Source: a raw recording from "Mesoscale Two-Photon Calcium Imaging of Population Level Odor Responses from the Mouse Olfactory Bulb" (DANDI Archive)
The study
The authors image the glomerular layer on the dorsal surface of both olfactory bulbs in awake, head-fixed mice on a running wheel, and ask how odours are represented across the population of glomeruli, during an odour and after it ends.

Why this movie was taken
It is an unselected excerpt of one random-order session, in which eleven odorants and mineral oil were each given for 1 s every 20 s. The female Thy1-GCaMP6f mouse expresses a calcium sensor that brightens as neurons become active. Top panel: fluorescence. Bottom panel: change from the mean before the first odour (dark grey none, white a rise, black a fall; -31% to +103%), smoothed, with dim pixels damped. Single plane, three stitched strips; black margins were not scanned. Pixels are 5 µm; six raw frames are averaged per frame, about 0.4 s apart, 0 to 59.76 s. Odours: 1,4-cineole 5.8-6.8 s, methyl salicylate 25.8-26.8 s, eugenol 45.8-46.8 s. The wheel record shows running from about 9 to 42 s. Motion and bleaching are not corrected; the view may be rotated or mirrored.

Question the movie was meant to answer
Does fluorescence change around each odour pulse, where, for how long, and does the pattern differ between odours?

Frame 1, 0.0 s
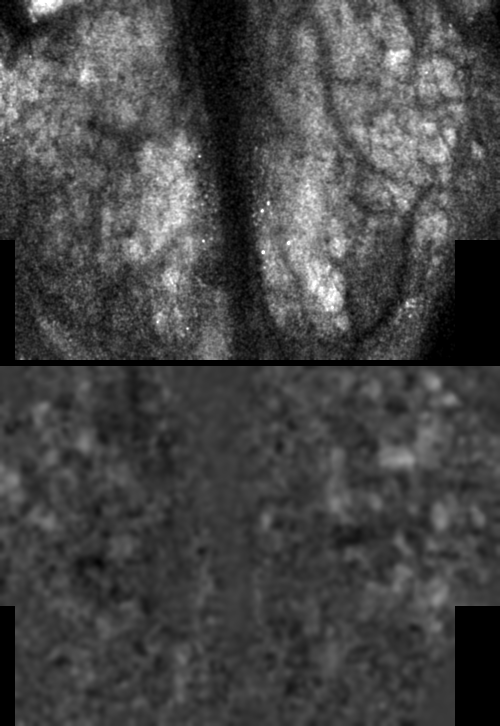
The two olfactory bulbs of an awake mouse lie side by side, separated by the dark midline gap. In the nose, each sensory neuron expresses essentially one odorant receptor type, and neurons sharing a receptor send their axons to the same few glomeruli. There they release glutamate onto the apical dendrites of mitral and tufted cells, while periglomerular and short-axon cells adjust the gain, largely through inhibition. In Thy1-GCaMP6f mice the sensor is mainly in mitral and tufted cells, so the signal reports calcium in the bulb's output neurons, mostly their dendritic tufts here, rather than in the sensory axons. The rounded bright patches, clearest in the lateral part of one bulb, are probably glomeruli; blood vessels, which lack sensor, cross them as dark bands. Brightness at rest also reflects expression and focal depth.

The experiment asks which glomeruli each odour recruits, and whether activity outlasts the 1 s pulse. The first, cineole, is almost 6 s away and the mouse is not yet running. The output neurons are in their resting state: the change map is mostly neutral, with weak scattered rises and falls. A few glomerulus-sized rises in the lateral bulb may be spontaneous, sniff-driven activity, but noise or small movement could also produce them.

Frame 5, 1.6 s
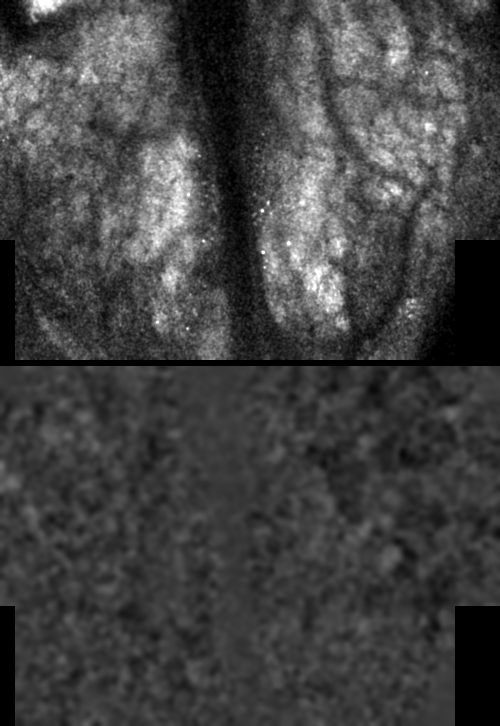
The output neurons of the lateral bulb settle back toward their resting level, still with no odour delivered. The glomerulus-sized rises noted there at the start have weakened by 0.4 s and mostly gone by 0.8 s. Their fading across several neighbouring patches over roughly half a second fits calcium being cleared from mitral and tufted dendrites after a brief spontaneous or sniff-driven burst, as GCaMP6f decays within a few hundred milliseconds. That makes single-frame noise a weaker explanation for the larger patches, though without a breathing record or motion correction, movement remains possible.

By 1.6 s parts of the same lateral region sit slightly below the pre-odour mean, while the other bulb stays near neutral. This may be only a lull between bouts of input, since the mean itself includes the earlier rises; a slight tissue or focus shift could do the same. Such fluctuations set the background against which a cineole response must stand out.

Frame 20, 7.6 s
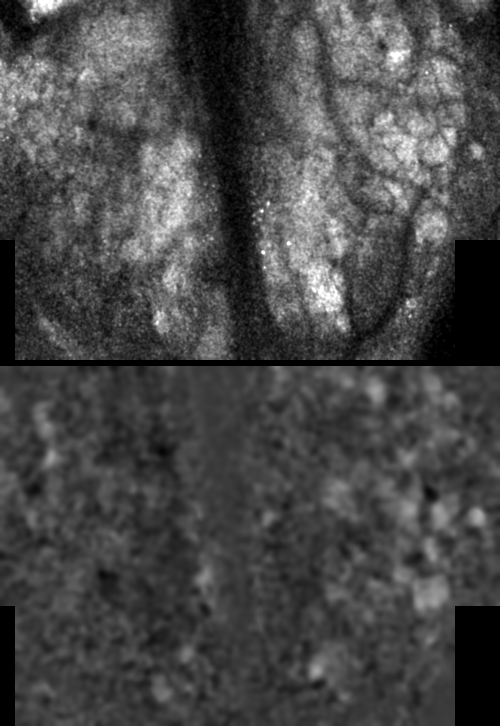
Mitral and tufted cells of the lateral bulb now appear to be responding to cineole. Until 5.6 s their glomeruli only flickered, including one compact rise just before the odour. At 6.4 s, during the pulse, a few small rises are present; by 7.6 s, 0.8 s after it ended, roughly ten discrete patches have brightened in the lateral bulb, some also evident in raw fluorescence, while their neighbours stay near baseline. That patchiness suggests that cineole drives selected receptor types, whose axons excite only their own glomeruli.

The late build-up probably combines odour delivery, the timing of the next inhalation and calcium accumulating over several sniffs; lingering odour could also sustain it. Running has not begun, so it is an unlikely cause. The other bulb shows only weak, scattered rises, perhaps because its glomeruli are less well in focus. Small dark spots beside bright ones could be inhibition, but slight tissue movement would do the same.

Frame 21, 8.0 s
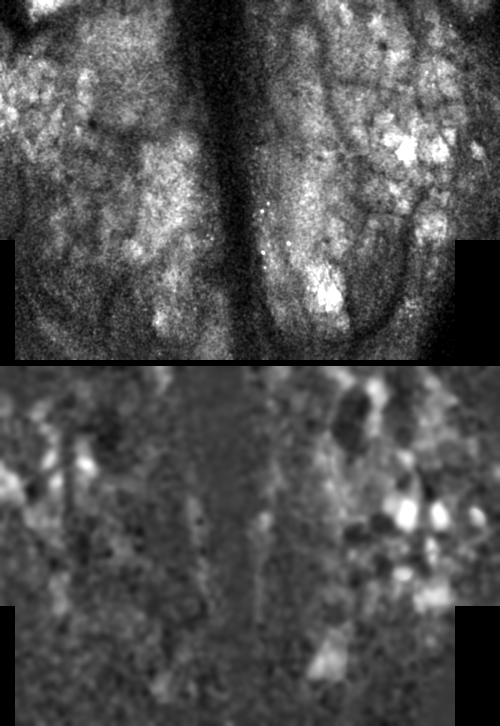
Mitral and tufted cells of many glomeruli in both bulbs surge within 0.4 s, 1.2 s after cineole ended. Two neighbouring lateral glomeruli, raised by about 40% at 7.6 s, now roughly double their fluorescence and are the strongest responders, but some fifteen patches in this bulb and about five in the other rise by more than 60%. So abrupt and widespread a step could reflect a fresh inhalation of lingering odour, adding calcium before the last rise clears; arousal or a burst of sniffing just before running could equally drive so many receptor types at once.

The other bulb's responding patches lie on its lateral side, and the best nearly match the first bulb's. That weakens my earlier suggestion that poor focus kept it quiet, and fits the roughly mirrored receptor maps known from other work.

Dark, glomerulus-sized areas beside the active ones could be lateral inhibition through periglomerular or short-axon cells. The tissue has moved sideways by less than 1 µm, so lateral displacement does not explain the surge, but faint edges along vessels and the midline leave a small focus shift possible as the mouse prepares to run. Weak rises and falls are therefore uncertain; the strongest compact rises are not.

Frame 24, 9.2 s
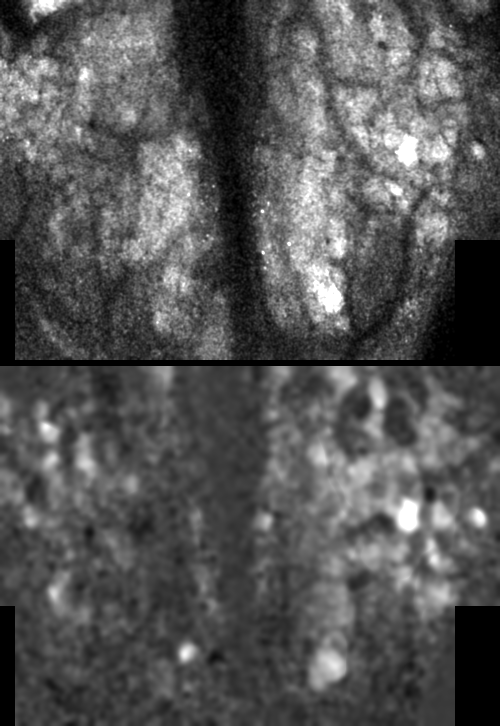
Mitral and tufted cells of the main cineole glomeruli keep responding 2.4 s after the pulse, but they do so unevenly. The two strongest neighbours dip at 8.4 s and rebound at 8.8 s; by 9.2 s one is still intense while the other has weakened again. Lateral patches in the other bulb also dip and partly recover. A shared dip and rebound suggests common inhalation-driven input, probably from lingering odour, but it could be movement, and frames this slow cannot resolve individual sniffs. The glomeruli's diverging time courses suggest differences in receptor input or local inhibition.

By 9.2 s, about when running begins, a weaker, broader rise spreads between and medial to the lateral glomeruli, and a compact patch, faint at 8.8 s, brightens in the other bulb. Faster sniffing or arousal could recruit more output neurons, but locomotor tissue displacement is equally plausible. Two dark areas flanking an active lateral patch persist throughout, making sustained suppression somewhat more plausible there, though a lasting focus shift remains possible.

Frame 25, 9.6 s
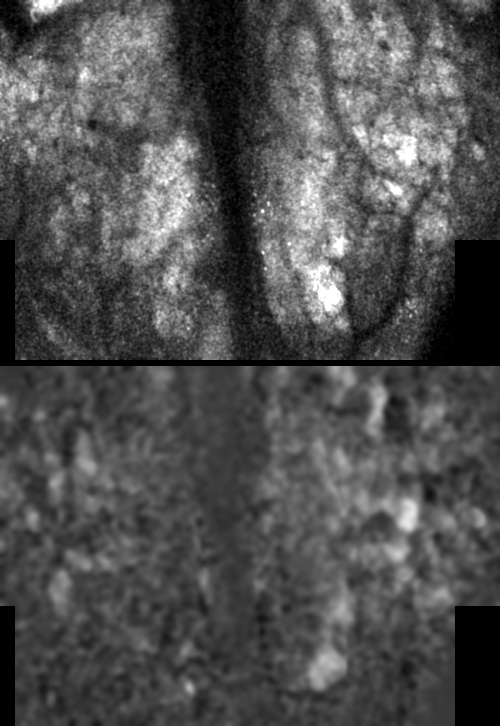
Mitral and tufted cell activity falls together across both bulbs, 2.8 s after cineole ended. The strongest lateral glomerulus keeps most of its rise, at about 80% above baseline, while its lateral neighbour and the outermost patch lose more than half of theirs. The other bulb's lateral patches weaken, and the compact patch that brightened at 9.2 s has almost gone. A drop this fast is consistent with calcium clearing between inhalations as lingering odour thins, though the earlier dip and rebound means it may not be the end of the response.

The broader rise medial to these glomeruli shrinks by only about a quarter and remains well above baseline, so it may still accompany the start of running, as a change in arousal or sniffing or as a focus shift. The tissue has by now moved sideways by about 3 µm, which is too little to carry a glomerulus out of place but enough to mark vessel edges. A large bright patch farther along the same bulb also fades by only about a quarter, so the decline is not uniform.

Of the two flanking dark areas, one is now nearly neutral while the other persists, weakening my case for sustained suppression on both sides.

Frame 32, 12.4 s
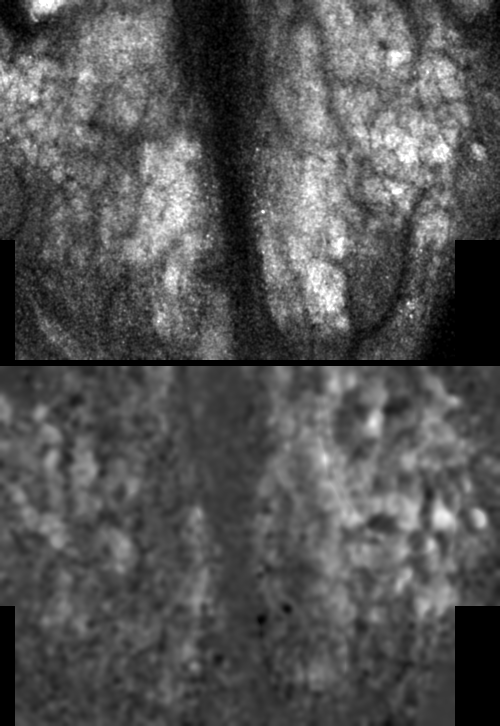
Mitral and tufted cells of the cineole glomeruli resume activity instead of returning quietly to baseline. By 10.4 s most lateral patches had faded and the main glomerulus stood nearly alone. At 11.2 s, 4.4 s after the pulse, it and its lateral neighbour surge together to about 90-100% above baseline. They then diverge: the neighbour drops at 11.6 s while the main one stays high, yet by 12.4 s the neighbour is again the stronger. These recurring surges at the same sites could reflect lingering odour drawn in by sniffing, perhaps with receptor input or inhibition differing between glomeruli. The mouse is now running, so faster sniffing or arousal could drive them just as well.

Movement is a real concern here. The more active bulb shifts sideways by about 6 µm, peaking at 11.2 s, and black points mark displaced bright specks near the midline. The surge keeps nearly its full size when the glomeruli are followed through this shift, so displacement within the plane does not explain it; a focus change still might inflate it, and the rise along a vessel edge is doubtful. The dark crescent beside the main glomerulus nearly vanishes at 10.4 s and then sharpens, which further weakens sustained inhibition.

The large patch farther along the bulb loses half its remaining rise at 10.0 s, so it lagged the others only briefly.

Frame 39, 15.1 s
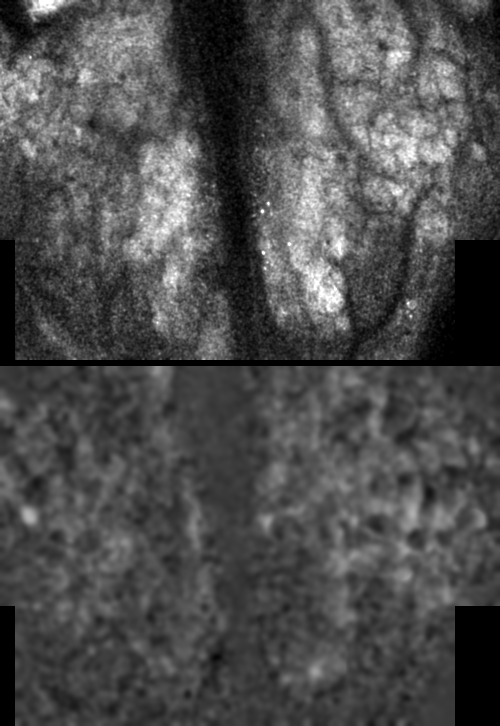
Mitral and tufted cells of the cineole glomeruli keep waxing and waning, and at 15.1 s, 8.3 s after the pulse, they are still clearly above the pre-odour level. The main glomerulus never falls below about 40% above baseline in this interval. Its lateral neighbour drops to about 25% at 12.7 s, while the main and outermost patches hold near 60%, and then the trio climbs to about 60% at 14.3-14.7 s and slips to 30-45% at 15.1 s. Such a lasting raised level is long for a 1 s pulse. Lingering odour could contribute, but the mouse has been running since about 9 s, so a running-related change in sniffing, arousal or focus now looks at least as likely.

Tissue displacement eases only slowly over this time, from about 4 to 2.5 µm, and does not follow the rapid rises and falls, so sideways movement is a poor explanation for them. The raised level could still include a focus shift lasting as long as the run.

One compact patch brightens in the lateral part of the other bulb at 15.1 s, also in raw fluorescence. It may be a spontaneous burst, but a single frame cannot exclude movement.

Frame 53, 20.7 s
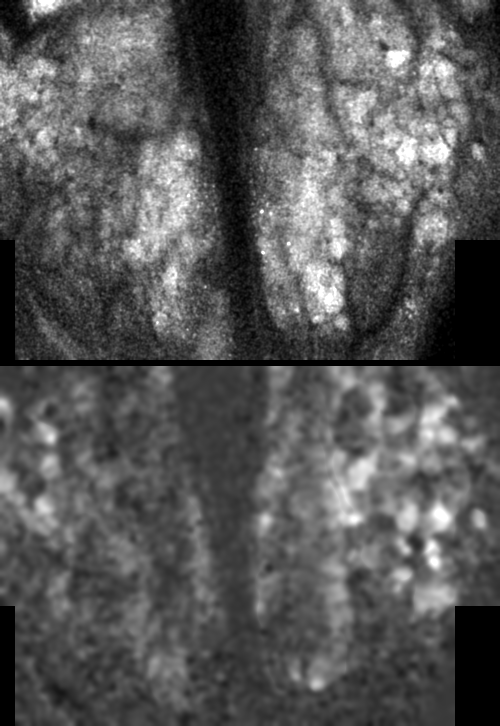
Mitral and tufted cells across much of the lateral bulb show a strong, odour-free burst of calcium at 20.7 s, 13.9 s after cineole ended and 5.1 s before the next odour. The former cineole sites had not returned to rest beforehand: they stayed about 20-60% above baseline while the mouse ran, with a weak peak at 17.9 s and a lull at 19.9 s. The burst includes these sites but spreads to more than twenty other glomeruli, several brighter in raw fluorescence too, and to lateral patches in the other bulb.

This weakens my emphasis on lingering cineole as the cause of the later surges. A vigorous sniffing bout while running is a plausible alternative: in other work, nasal airflow itself drives glomerular activity, and ambient odours add a little input (PMC13116878). Arousal could also raise output-cell excitability. The tissue hardly moves in the plane as the burst appears, by less than 1 µm, and another mouse of this study, sitting still with steady tissue, shows a similar odour-free volley across many lateral glomeruli. Much of the burst is therefore probably neural, although fine streaks along a vessel leave some focus change possible.

The compact patch seen at 15.1 s in the other bulb was still present at 15.9 s, making single-frame noise unlikely.

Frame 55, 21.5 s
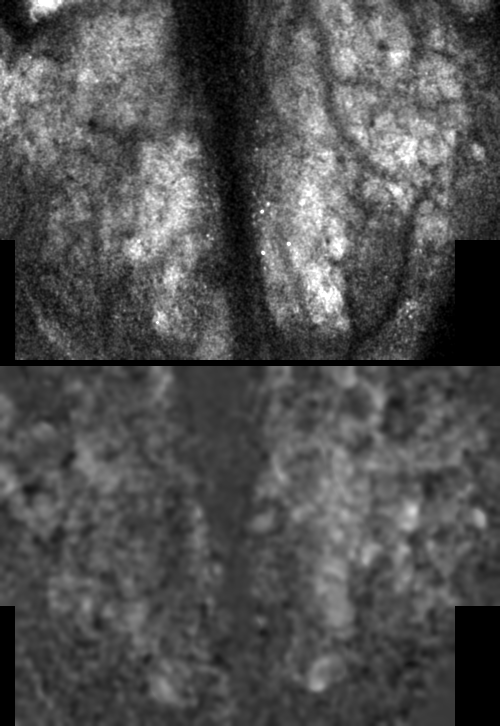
Mitral and tufted cells of the lateral bulb end their odour-free burst over about 0.8 s. It weakens at 21.1 s, and by 21.5 s the strongest rises have gone, with lateral patches in the other bulb fading too. The bulb falls back to the raised level it held before the burst, not to the pre-odour baseline. A brief, shared volley followed by calcium clearance, riding on a steadier running-related level, fits this best, so a single sniffing bout on top of a lasting change in sniffing or arousal is a reasonable guess.

The decline is uneven in a familiar way: the main cineole glomerulus and the outermost patch hold near 50%, while the neighbour between them drops to about 25%, as at 12.7 s. This repeat, now without odour being delivered, suggests glomerulus-specific input or inhibition, although a recurring focus change could favour the same sites.

Sideways displacement stays nearly constant through the rise and fall, so it explains neither. The broad medial band fades less and lacks glomerular outlines, so it may reflect a focus change or diffuse dendritic signal.

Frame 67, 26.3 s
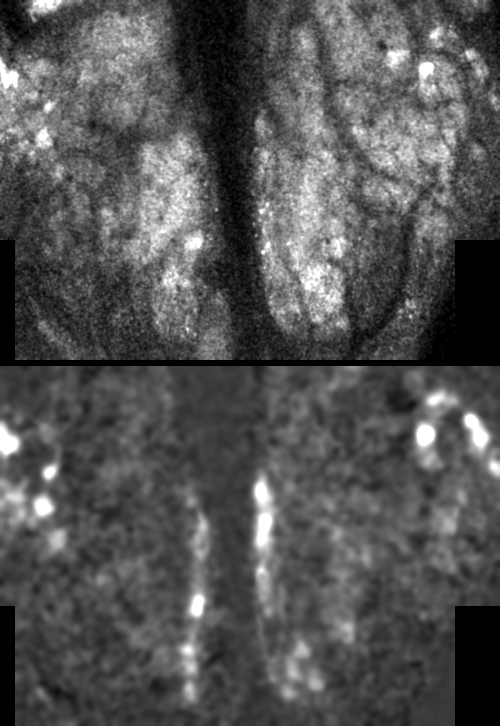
Mitral and tufted cells respond strongly to methyl salicylate within about half a second of its onset. Through 22-25.5 s the former cineole glomeruli and the medial tissue had stayed raised while the mouse ran, but without another burst like the one at 20.7 s. At 26.3 s compact glomeruli at the outer lateral margins of both bulbs light up, also in raw fluorescence. The main cineole glomerulus instead dips from about 45 to 20%, as do former cineole sites in the other bulb, which suggests that the new odour briefly suppresses glomeruli it does not excite. This different, roughly mirrored pattern fits an odour recruiting another set of receptor types, and its speed suggests an inhalation early in the pulse.

Beaded rises also line the medial edges of both bulbs, as strong as the lateral ones. They appear with the odour and the tissue moves by less than 2 µm, so a sideways shift does not explain them; a shift would also brighten one edge and dim the other. Other mice in this study, sitting still, show the same bilateral edge rises to other odours but not to the solvent, mineral oil. They are therefore probably glomeruli near the dorsomedial border. In other work most receptor types have a lateral and a medial glomerulus in each bulb (PMC6933389), so these may be medial partners, though that is a guess.

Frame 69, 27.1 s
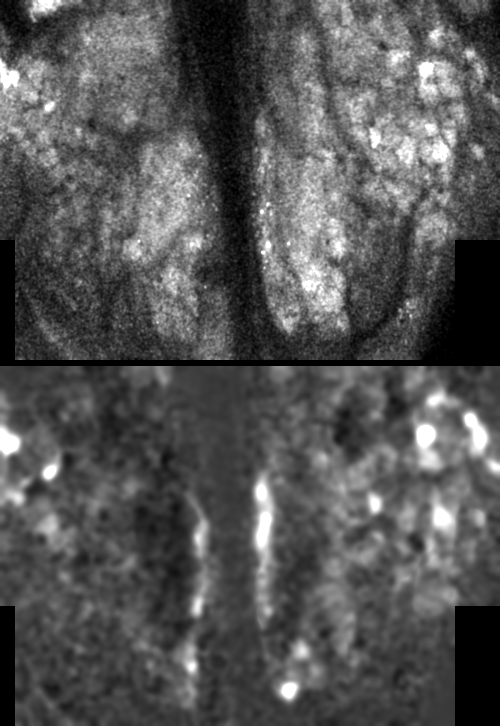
Mitral and tufted cells keep up the methyl salicylate response as the pulse ends at 26.8 s, but it now evolves from glomerulus to glomerulus. The early outer lateral glomeruli of the more fully responding bulb stay strong, and two deeper ones join them. The first, already well up by 26.7 s, is the lateral neighbour of the main cineole glomerulus, so this site has risen after both odours and in the odour-free burst. The second, more medial, is only moderately raised at 26.7 s and intense at 27.1 s. Late recruitment fits less sensitive receptors crossing threshold as odour accumulates over inhalations, or slower local excitation.

In the other bulb, one lateral glomerulus bright at 26.3 s has largely faded while two neighbours persist, perhaps through local inhibition or receptor adaptation. A compact spot near the medial end of the first bulb becomes intense by 26.7 s and holds.

Both medial edges remain bright, and the tissue just beside them darkens by roughly 10% of baseline. The tissue has moved by only about 1 µm since before the pulse, so inhibition spreading from the active edge glomeruli is a reasonable explanation; a small focus shift cannot be excluded.

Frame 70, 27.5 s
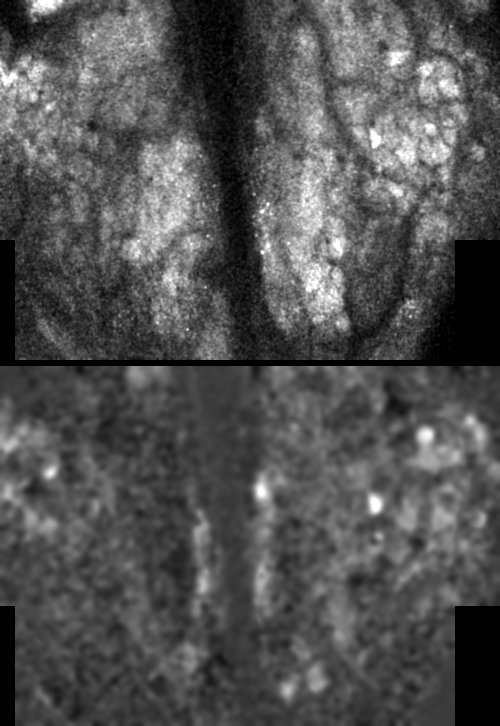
Most mitral and tufted cells responding to methyl salicylate begin to fall back within 0.4 s, 0.7 s after the pulse ended. The outer lateral glomeruli of both bulbs dim together, as does one of the two late-recruited patches, which returns to about the level it held while running before the odour. The more medial of that pair stays intense, also in raw fluorescence. A shared drop fits calcium clearing between inhalations as odour thins. The hold-out may receive input from a more sensitive or slowly adapting receptor type, or weaker local inhibition; one frame cannot decide. Its split from its late partner suggests that the second group was not a single functional unit.

Both medial edges fade in the same frame as the lateral glomeruli, though one spot stays strong, and the darker bands beside them begin to recover. Edge excitation and neighbouring darkening that rise and fall with the odour response, while the tissue stays within about 1 µm of its place, support a neural origin: activated medial glomeruli with suppressed surroundings. A thin streak near a lateral vessel shows that slight movement or focus change still adds to some of the weaker changes.

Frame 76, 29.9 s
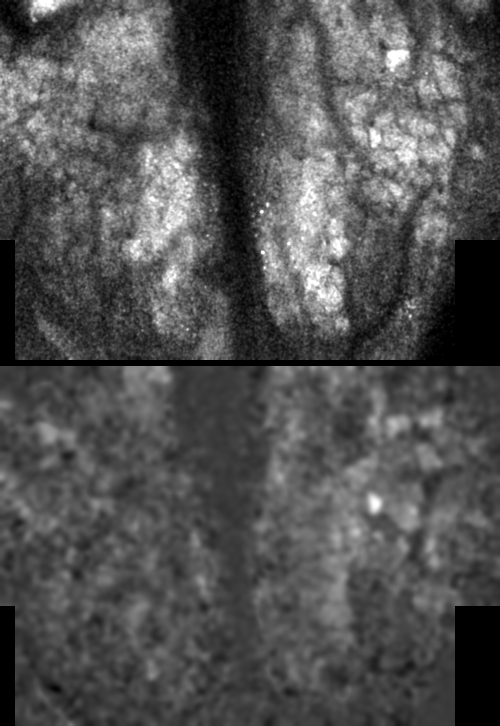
Mitral and tufted cells of one glomerulus stay strongly active 3.1 s after methyl salicylate ended, while the rest of the response dies away. The outer lateral glomeruli of both bulbs are near the pre-odour baseline by 28.3-28.7 s, and several in the hold-out's bulb end below the raised level they had held while the mouse ran before the odour. Receptor adaptation or lingering inhibition could cause that undershoot. The hold-out remains roughly doubled in every frame and bright in raw fluorescence. GCaMP6f clears within a few hundred milliseconds, so residual calcium cannot explain this; these output neurons probably keep receiving input or keep firing. Lingering odour at a high-affinity receptor type would suit, as would slow adaptation or persistent local excitation.

Both medial edges also fade by 28.7 s, in step with most lateral glomeruli, as expected if they belong to the same odour response.

Weaker lateral patches, including the former cineole sites, and a broad medial rise are present again at 29.5-29.9 s at about the level seen throughout the run, so they are probably the same running-related activity or focus change rather than a new response. The hold-out's steadiness through this makes movement a poor explanation for it.

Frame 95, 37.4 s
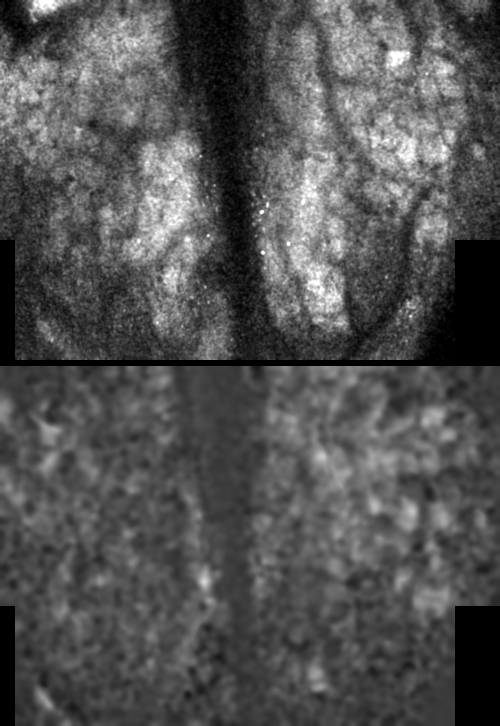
Mitral and tufted cells of the hold-out glomerulus gradually wind down, ending the strongest methyl salicylate response. Their signal is still more than 80% above baseline at 31.1 s, 4.3 s after the pulse, then slides to about 60% by 32-33 s and about 50% by 34-36 s, and hovers there to 37.4 s, still somewhat above the roughly 35% it showed during running before the odour. This decline, spread over several seconds and much slower than GCaMP6f decay, suggests that lingering odour is falling below what even this glomerulus needs, or that receptor adaptation or inhibition is catching up.

The former cineole glomeruli remain raised by about 20-70% and fluctuate, with no odour given, and the broad medial rise persists. Both have lasted as long as the run, so sniffing, arousal or a focus change that accompanies running is a better explanation than either odour. The early methyl salicylate glomeruli in the same bulb stay unusually quiet meanwhile, which fits lasting adaptation or suppression.

The opposite bulb's medial edge carries a thin line, a rise of about 20%, that comes and goes without odour, including at 33.5 and 37.4 s. It is far weaker than the beaded rise during methyl salicylate, so it probably reflects slight tissue or focus shift and does not count against a real odour response at that edge.

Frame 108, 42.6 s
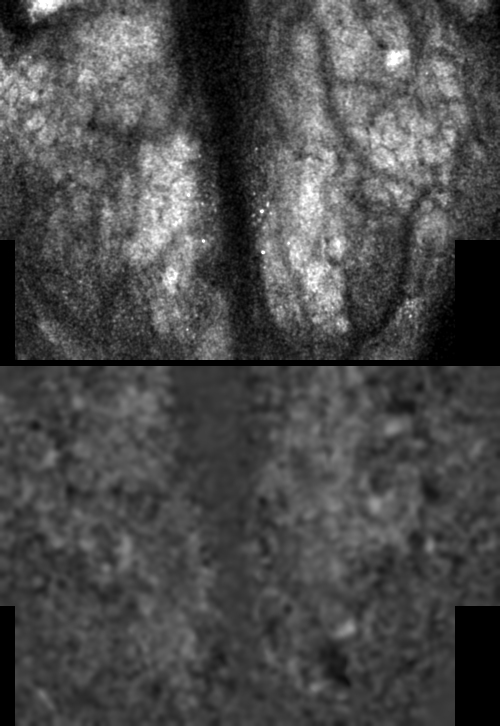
Mitral and tufted cells settle close to their pre-odour state as running ends at about 42 s. Lateral glomeruli still raised at 37.4 s persist through 39.0 s, weaken by 39.8 s, and partly recover at 41.8 s. Then the three former cineole sites fall from about 20-45% to 0-20% by 42.6 s. They had stayed raised, on average by about 35-60%, for the whole run, so their fall as the mouse stops ties most of that activity to running rather than to odour. Faster sniffing or higher arousal could sustain it, and so could a focus change lasting through the run; without a breathing record these cannot be separated. No comparable burst appears in either bulb.

The methyl salicylate hold-out declines less sharply, keeping about 40% of rise at 42.6 s.

The opposite bulb's medial edge brightens weakly as a thin continuous line at 39.0-39.8 s, then fades. With no new odour and no glomerular outline, this favours slight tissue shift; it is much fainter than the beaded odour response there. A weak diffuse medial rise remains in both bulbs. Farther along the more active bulb, the large patch that brightened as running began now turns darker than baseline beside a compact rise. Its switch with running suggests the same change of state or focus rather than local inhibition.

